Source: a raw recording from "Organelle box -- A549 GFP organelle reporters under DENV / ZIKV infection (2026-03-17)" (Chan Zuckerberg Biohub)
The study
Live A549 human lung adenocarcinoma cells, each well carrying one GFP-tagged marker (NPM1, H2BC21, ACTB, SLC3A2 or G3BP1), were imaged in 3D every 6 h on a spinning-disk confocal in two uninfected wells, one Dengue-virus well and one Zika-virus well.

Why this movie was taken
It is one uninfected control field (well B5) from the G3BP1 set (17 uninfected, 9 Dengue, 9 Zika fields), collected for comparison with infected wells; nobody chose it for its content. Left panel: GFP-tagged G3BP1, listed as a stress-granule marker, as a maximum projection that may not span the whole cell depth (gamma 0.7; brightest parts can saturate). Right panel: one plane of label-free phase reconstructed from brightfield, same field. 0.353 µm per pixel. Five frames, at 0, 6, 12, 18 and 24 h after the first frame; filming began a few hours after virus was added to the infected wells. No virus was added here, and no channel reports infection. Cells can move, divide or detach unseen between frames. No correction for bleaching, drift or focus. Fields of one well may overlap and are not independent replicates.

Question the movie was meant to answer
How are the G3BP1 signal, cell shape and cell number distributed in uninfected cells, and do they change over 24 h?

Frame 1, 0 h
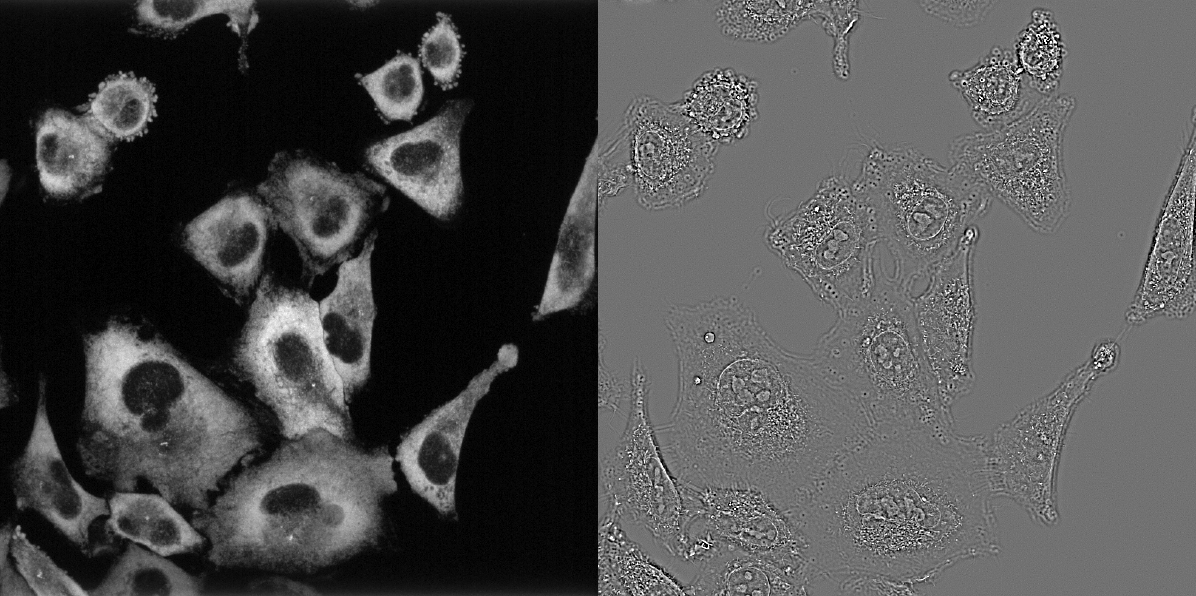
These A549 cells carry GFP-tagged G3BP1, an RNA-binding protein that normally stays dispersed in the cytoplasm. In other work, when stress blocks translation initiation and polysomes release their mRNA, G3BP1 binds the exposed RNA and condenses with it into stress granules. Flaviviruses can interfere with this response, so these uninfected cells set the baseline: how G3BP1 is distributed, and how cells spread and multiply without virus.

At this first time point the cells look largely unstressed by that measure. G3BP1 fills the cytoplasm almost evenly and is largely kept out of the nuclei, whose prominent nucleoli show in phase. A few cells hold one or several tiny bright puncta near the nucleus. These are too sparse to resemble a full stress-granule response and could be small condensates or GFP in lysosomes.

The population is sparse and varied. Most cells adhere and spread as polygons or spindles, some touching along narrow borders, and one trails a long process ending in a knob. Two very large, flat cells have lobed nuclei, probably from polyploidy or an earlier faulty division. Several small, compact cells carry knobby surface protrusions, perhaps blebs; they may be respreading after division or losing adhesion, which one frame cannot decide.

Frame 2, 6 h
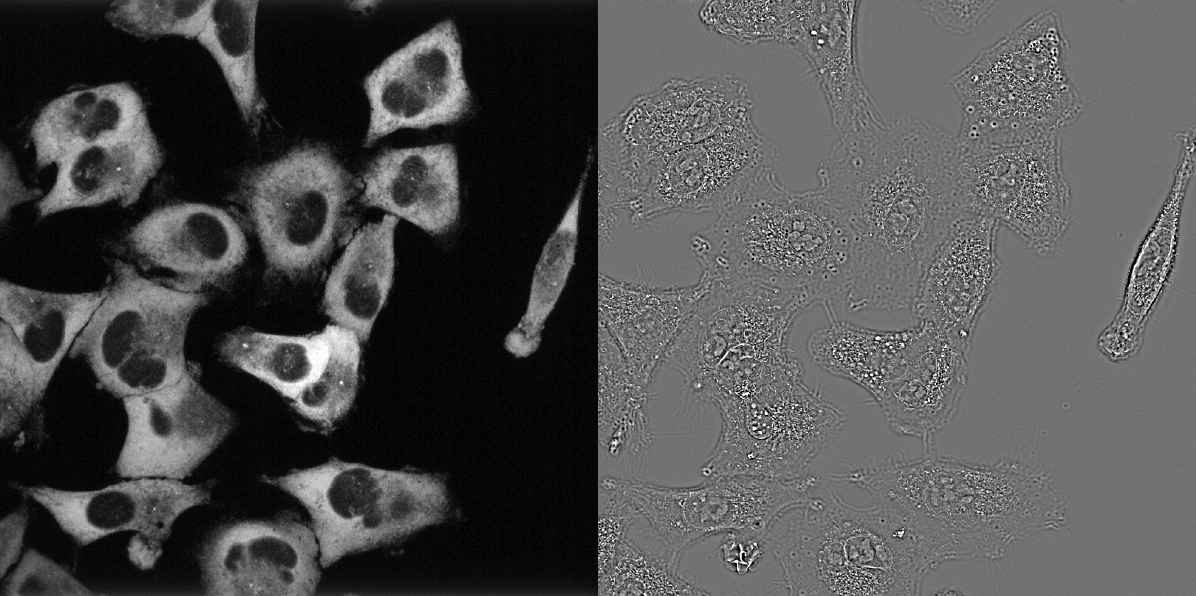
These uninfected cells kept spreading and rearranging, with hardly any change in number, while G3BP1 stayed diffuse in the cytoplasm and largely outside nuclei. Only a few bright puncta remain, so there is no sign at 6 h of a broad stress-granule response.

At the upper left, the compact, knobby cell and its neighbour have given way to a flat, smooth-edged pair. If they are the same cells, this favours respreading, perhaps after division, over loss of adhesion. The upper right does not fit so simply: two compact cells and a flat triangular one stood there, and now there are only two flat cells. The one in the compact cells' place holds at least two well-separated nuclei or lobes. The two may have fused or failed to separate after a division, or one may have left.

Neither very large cell is recognisable at its old size. Two cells near the upper one's place share a thin border; one holds two large nuclei or lobes, the other only a small, teardrop-shaped one. An uneven division of a polyploid cell could produce this, but migration could too, as no mitosis was caught.

A knob-ended spindle cell stands alone, though I cannot tell which earlier cell it was. A small, refractile blebbed body at a lower cell may be a dying cell or shed fragment.

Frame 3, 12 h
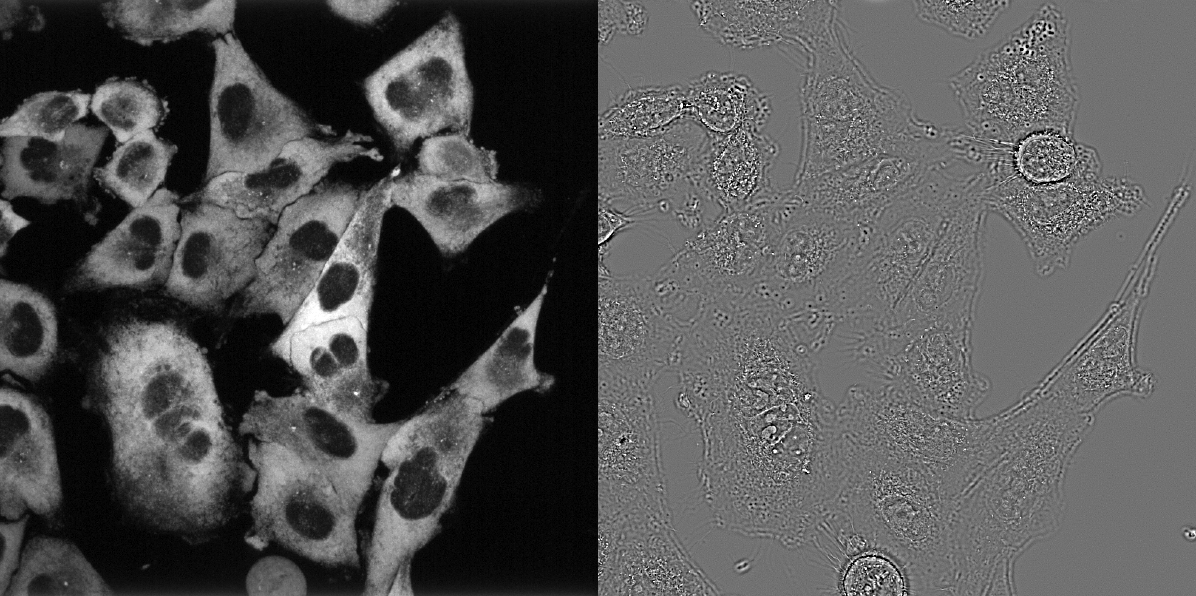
These uninfected cells are probably proliferating, and the group is closing its gaps: by a rough count, cells in the field rise from about 23 to 29, though migration could contribute. Two cells have rounded up with sharp, refractile edges, one in the upper right cluster and one at the lower edge. G3BP1 fills the lower one without a dark nucleus, as expected once the nuclear envelope breaks down in mitosis; no chromosomes can be identified to confirm this. The upper one still has a round, G3BP1-poorer centre, so its nucleus may be intact, before or after mitosis or in a cell that has merely rounded. Small, compact, knobby cells again lie at upper left, now three, perhaps recent daughters.

The bright pair probably persists, now elongated along a shared border. Both cells still hold more G3BP1 than their neighbours, suggesting a stable, possibly inherited expression level. Puncta stay few, so crowding brings no broad stress-granule response.

A giant cell with several nuclei or lobes now lies near the unequal pair's former place. This weakens my uneven-division idea: fusion, failed division or simple migration also fit. The spindle cell has probably joined the group, leaving a long process behind it.

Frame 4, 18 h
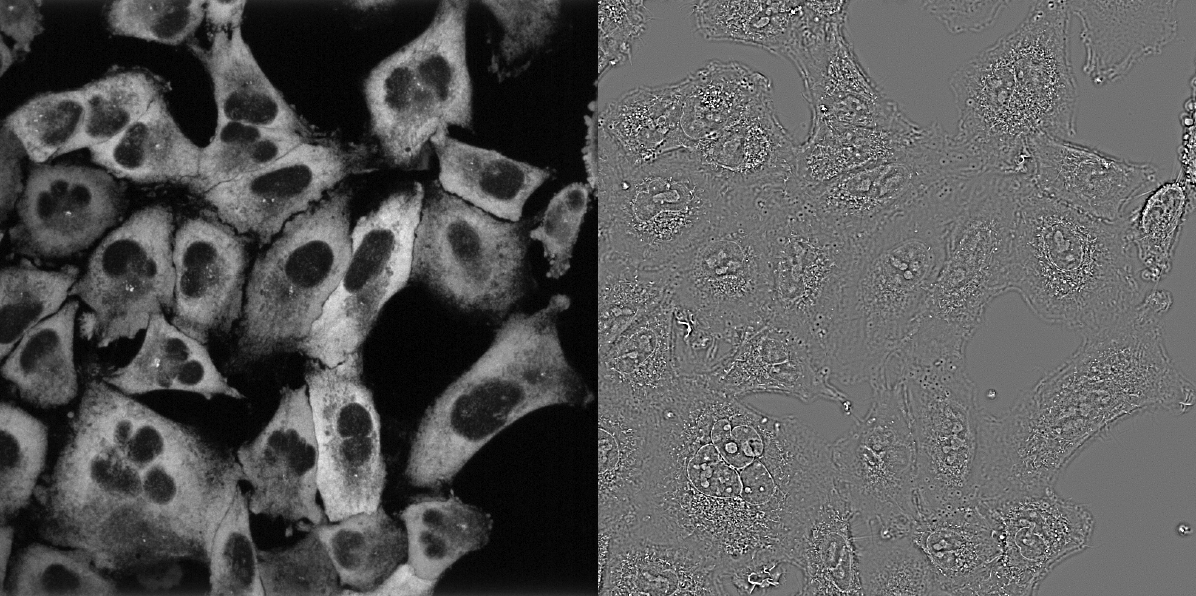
The uninfected population keeps adding cells and filling gaps: roughly 37 cells, cut-off ones included, against 29 six hours ago, covering about 56% of the field instead of 45%. Division probably contributes, but neither cell that was rounded at 12 h can be followed through one. Both have lost their round shape. At the upper right, the rounded cell and its flat neighbour have been replaced by two flat cells, as expected if the first simply respread, unless a daughter moved away. At the lower edge two small cells sit side by side about 30-60 µm from the rounded cell's place. They could be its daughters, yet both are richer in G3BP1 than it was, and a G3BP1-poor flat cell lies nearer. The compact, knobby cells at upper left have flattened into a smooth-edged group, again favouring respreading over loss of adhesion.

The giant cell now shows about four separate rounded nuclei or lobes, with sharp envelopes in phase. It is probably multinucleate, through failed division or fusion.

The G3BP1-rich pair has drawn apart to a narrow contact, and both cells remain brighter than most neighbours, supporting a stable expression difference. Another bright cell is cut off by the lower edge, so high expression may not be confined to this pair. G3BP1 stays diffuse. Small clusters of puncta beside several nuclei are still too few for a broad stress-granule response. At the right edge, a narrow, refractile cell could be dividing, detaching or migrating.

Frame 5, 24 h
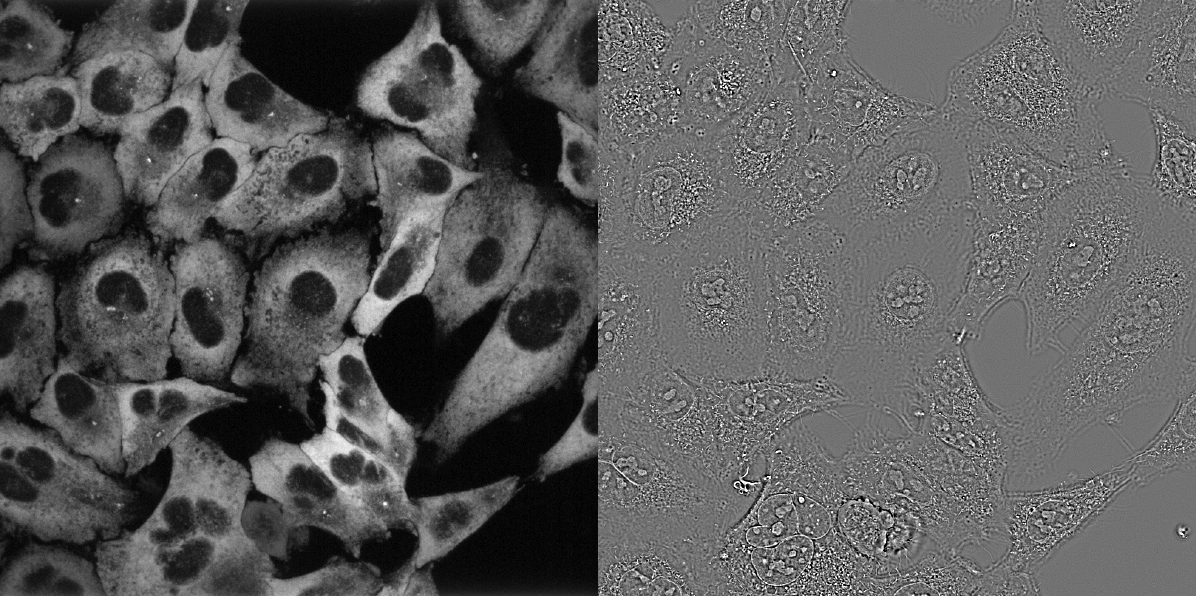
The uninfected cells now close the sheet mainly by spreading and repacking, and after 24 h G3BP1 is still diffuse and outside the nuclei. A rough count stays at about 37, as at 18 h, while the area they cover rises from about 56% to 64% of the field, so any division in this interval is not visible as a net gain. The upper left has almost filled without more cells there, while gaps remain on the right. The few puncta beside nuclei are no more widespread, so there is still no sign of a broad stress-granule response in the denser group.

The upper G3BP1-rich cell has narrowed, keeping a thin contact with the lower group. At the lower cell's place, about four nuclei or nuclear lobes now lie in a tight cluster of at least two bright cells, separated by a sharp border. Division with inherited expression would explain this, but the bright cell cut off by the lower edge at 18 h could also have moved in, and no mitosis was caught.

The cell with about four nuclei or lobes is probably the same giant cell, shifted downward and less spread. Its envelopes remain distinct, supporting a lasting multinucleate state. Beside it, a G3BP1-poor cell has rounded up with a rough, refractile edge, next to a smaller refractile, knobby body. A G3BP1-poor flat cell lay nearby at 18 h and may be the same one. It could be in mitosis or dying, and no later frame can settle which.

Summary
G3BP1 is an RNA-binding protein that stays dispersed while translation proceeds. In other work, mRNA released from polysomes under stress drives its condensation into stress granules [PMC10824102]. In these uninfected A549 cells it was cytoplasmic, mostly diffuse and largely outside the nuclei in all five frames, with only a few puncta.

The cells meanwhile changed shape and became denser. At 0 h the group was sparse and included compact, knobby cells. By 6 h the upper-left ones had probably respread, while two at the upper right gave way to a single cell with separate nuclear lobes. At 12 h two cells were rounded; only the lower lacked a nucleus-like dark zone and so looked mitotic. Neither could be followed through division: the upper probably respread, and the two small cells near the lower one's place at 18 h are uncertain daughters.

By 18-24 h the cells formed nearly continuous sheets with gaps. A giant multinucleate cell probably persisted from 12 h, and a G3BP1-poor cell was rounded at 24 h, in mitosis or dying.

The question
The movie answers partly. G3BP1 was cytoplasmic with cell-to-cell differences: the brightest cells had up to about twice the signal of typical neighbours. Bright puncta stayed at about one or two per cell, with no upward trend; the same count rose more than tenfold in one Zika-virus field of this set, so it can detect a broad granule response. Tiny, out-of-projection or short-lived granules could be missed: in G3BP1-GFP A549 cells, granules formed within an hour of a chemical stress and mostly cleared within about 3 h of washout [PMC12978184], inside one six-hour gap.

Cell shape shifted from isolated polygons, spindles and compact cells (0-6 h) toward closely packed cells (18-24 h), though spindle-like and giant cells remained. By a rough count including cut-off edge cells, number was about 22, 23, 29, 37 and 37, so the rise fell between 6 and 18 h; covered area rose throughout, from about 33% to 64% of the field. Division probably contributed, but six-hour gaps hide migration and loss. One field cannot represent the well or show how infection differs.

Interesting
1. G3BP1-rich cells. One bright cell at 0 h may have become the bright pair at 6 h and part of the bright group at 24 h. This could mean inherited expression, perhaps from tag copy number or a stable promoter state. I am moderately sure the difference persists, less sure of the lineage, because another bright cell stood at the field edge at 18 h. Tracking every 10 minutes and sorting bright and dim clones would test it. High G3BP1 can itself promote granules in other work [PMC13036192], so bright cells could bias infection comparisons.

2. Lasting abnormal nuclei. The giant cell kept about four nuclei or lobes from 18 to 24 h. An upper-right cell with a lobed or double nucleus apparently stayed undivided from 6 to 24 h, and stood where two compact cells had been at 0 h. Fusion or failed cytokinesis followed by slow cycling or arrest is possible; I am fairly sure of the nuclei, unsure of the cause. Drug-induced giant A549 cells can resume division once the drug is removed [PMC6199859], so arrest need not be permanent. DNA and membrane labels, p21 staining and tracking would help.

3. Puncta beside nuclei. They could be small condensates or lysosomal GFP; I cannot tell. Poly(A) RNA, TIA1 and LAMP1 labelling, with arsenite as a positive control, would separate these.

